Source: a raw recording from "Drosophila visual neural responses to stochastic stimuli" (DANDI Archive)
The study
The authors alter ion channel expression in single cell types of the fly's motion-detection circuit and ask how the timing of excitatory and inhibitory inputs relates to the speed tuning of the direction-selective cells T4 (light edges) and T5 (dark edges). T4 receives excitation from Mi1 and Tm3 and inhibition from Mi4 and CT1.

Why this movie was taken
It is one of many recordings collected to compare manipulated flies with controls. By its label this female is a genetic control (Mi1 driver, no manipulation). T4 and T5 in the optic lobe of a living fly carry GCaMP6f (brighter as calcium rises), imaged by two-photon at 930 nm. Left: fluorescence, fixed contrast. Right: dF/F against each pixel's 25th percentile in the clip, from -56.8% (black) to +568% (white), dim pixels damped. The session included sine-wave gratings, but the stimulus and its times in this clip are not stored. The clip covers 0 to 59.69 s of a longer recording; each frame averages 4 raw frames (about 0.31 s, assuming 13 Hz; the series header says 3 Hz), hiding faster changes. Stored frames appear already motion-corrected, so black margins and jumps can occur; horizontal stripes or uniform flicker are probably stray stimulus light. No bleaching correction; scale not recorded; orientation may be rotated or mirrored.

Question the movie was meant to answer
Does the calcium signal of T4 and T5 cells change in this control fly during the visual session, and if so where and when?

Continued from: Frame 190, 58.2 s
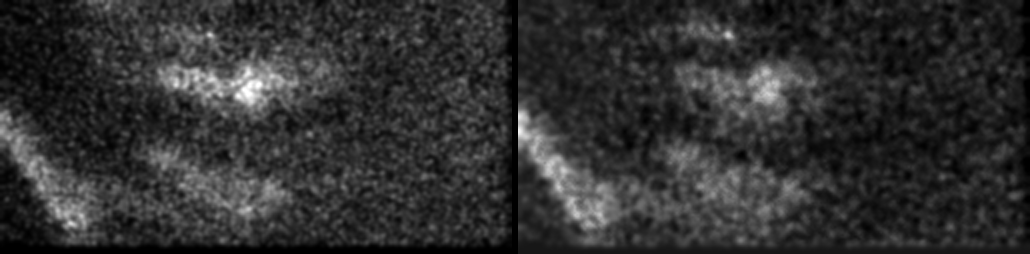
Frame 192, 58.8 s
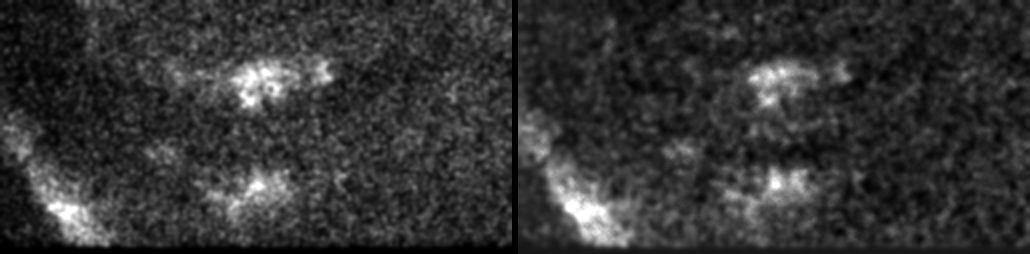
The fourth bout is completing the handover it had begun, and the active T4/T5 processes now match the third bout near 34 s: a compact upper core, a strong deep patch in the lower band, and a bright deep margin cluster. In the upper strip, the clumps nearer the margin fall to a trace and the centre of activity moves farther along, leaving a sharply defined core that is no stronger overall than before. A separate spot toward the far end appears by 58.5 s. Its signal is modest but clearly above its level before 57.5 s, so it is probably early recruitment of the next cells, helped by refocusing. In the lower band, the seam-side tuft shrinks to a weak remnant as the deep patch brightens over 0.6 s. Along the margin, the shallow end dims while the deep cluster intensifies.

Sharper texture from 58.5 s shows that the diffuseness at 58.2 s was partly defocus, and refocusing probably inflates these rises. It cannot easily explain the simultaneous fading nearby. The match, again about 24 s later, further supports a repeated stimulus driving neighbouring receptive fields in order.

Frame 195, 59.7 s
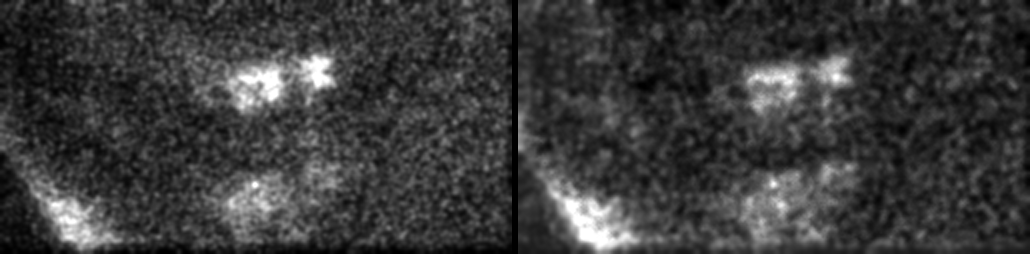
The fourth bout is still running as the clip ends, and T4/T5 activity has spread toward the far end in both bands. In the upper strip, the core stays active while its neighbour strengthens through 59.4 s, until its signal rivals the core's at 59.7 s, which supports real recruitment. In the lower band, the deep patch spreads over a wider area and its peak softens, but its total signal does not fall. A fainter patch joins beyond it by 59.7 s, and the seam-side tuft fades out. The deep margin cluster remains strong as the shallow end fades, partly through tissue displacement.

The paired upper spots recall 11.4 s, about 48 s earlier, whereas the core was fading at the matching point near 35 s. A repeated drive with variable responses fits, though focus shifts contribute. Calcium clearly changes in this control fly, in localized groups and recurring bouts. The three bouts that sweep the strip and margin in this order began near 7, 32 and 56 s, each as stray display light started to climb, and the other two fell in its decline. Visual drive is therefore very likely, although without the stored stimulus the link to the gratings themselves remains unproven.

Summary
T4 and T5 cells compute the direction of light and dark edges from excitatory and inhibitory inputs that differ in timing and position. GCaMP6f reports the resulting calcium. In this control fly, labelled processes on both sides of a dark seam were near rest at 0 s, with weak transients before a strong bout at about 7 to 14 s. Activity passed along the seam-side strip, away from the margin, as lower neurites handed over to a deeper patch and the margin filled from shallow to deep; far-end sites came last. After quiet near 20 s, a second bout (about 23 to 26 s) engaged central sites, moving in opposite directions in the two bands. A third (about 31 to 37 s) began at the far end, then repeated the strip, tuft, margin and deep-patch order. After rest, a bout at about 46 to 49 s moved along the upper strip toward the margin. A last bout began by 56.3 s, repeated the strip-to-margin handover and was still running at 59.7 s. Fluorescence outside the tissue, probably stray display light, rose and fell with a period of about 24 s: bouts came as it climbed or declined, and cells were mostly quiet while it was steady. Fading probably reflects ended excitation, calcium clearance and indicator decay, sometimes exaggerated by focus shifts.

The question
Yes, calcium changes in this fly, in localized groups of T4/T5 processes. The movie answers whether, where and when clearly at the level of tissue regions. Near-rest at 0 s contrasts with the upper core, deep patch and margin at 11.4 s, the strip, tuft and far-end sites at 32.6 s, the core at 47.7 s, and the core and margin at 59.7 s. Stray light is present and lifts dF/F across the whole field, but it is smooth and even, so it cannot produce local, moving signals. Its cycle gives a partial record of the display and makes visual drive very likely. The movie only partly answers the visual question: without the stored stimulus, it cannot link bouts to gratings, separate T4 from T5, identify layers or measure speed tuning.

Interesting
First, the strip, lower neurites and margin were recruited in similar order near 8, 32 and 56 s, each time as the display brightened; the strip's activity advanced by about its own length in roughly 4 s in the first bout. This fits a bright edge crossing neighbouring receptive fields. In four of five other control flies, strong local activity also clustered at similar clip times. I am confident of the recurrence, moderately of its cause. Aligning the full recording to the stimulus log would test it.

Second, the bouts near 25 and 47.7 s fell in the dimming phase and moved differently; at 47.7 s the strip and lower band ran in reverse. In other work T4 responds to moving bright edges and T5 to dark ones (PMC7069908), so brightening bouts may be mostly T4 and dimming bouts mostly T5. Confidence is low to moderate. T4- or T5-specific drivers with ON and OFF edges in each direction would test it.

Third, the far-end sites came last in the first bout but led the third, before the light climbed, and responses varied between matching bouts. Different motion directions, behavioural state or focus could explain this; confidence is low. Repeated identical stimuli, volumetric imaging with a calcium-insensitive reference fluorophore, and tracked behaviour would help.

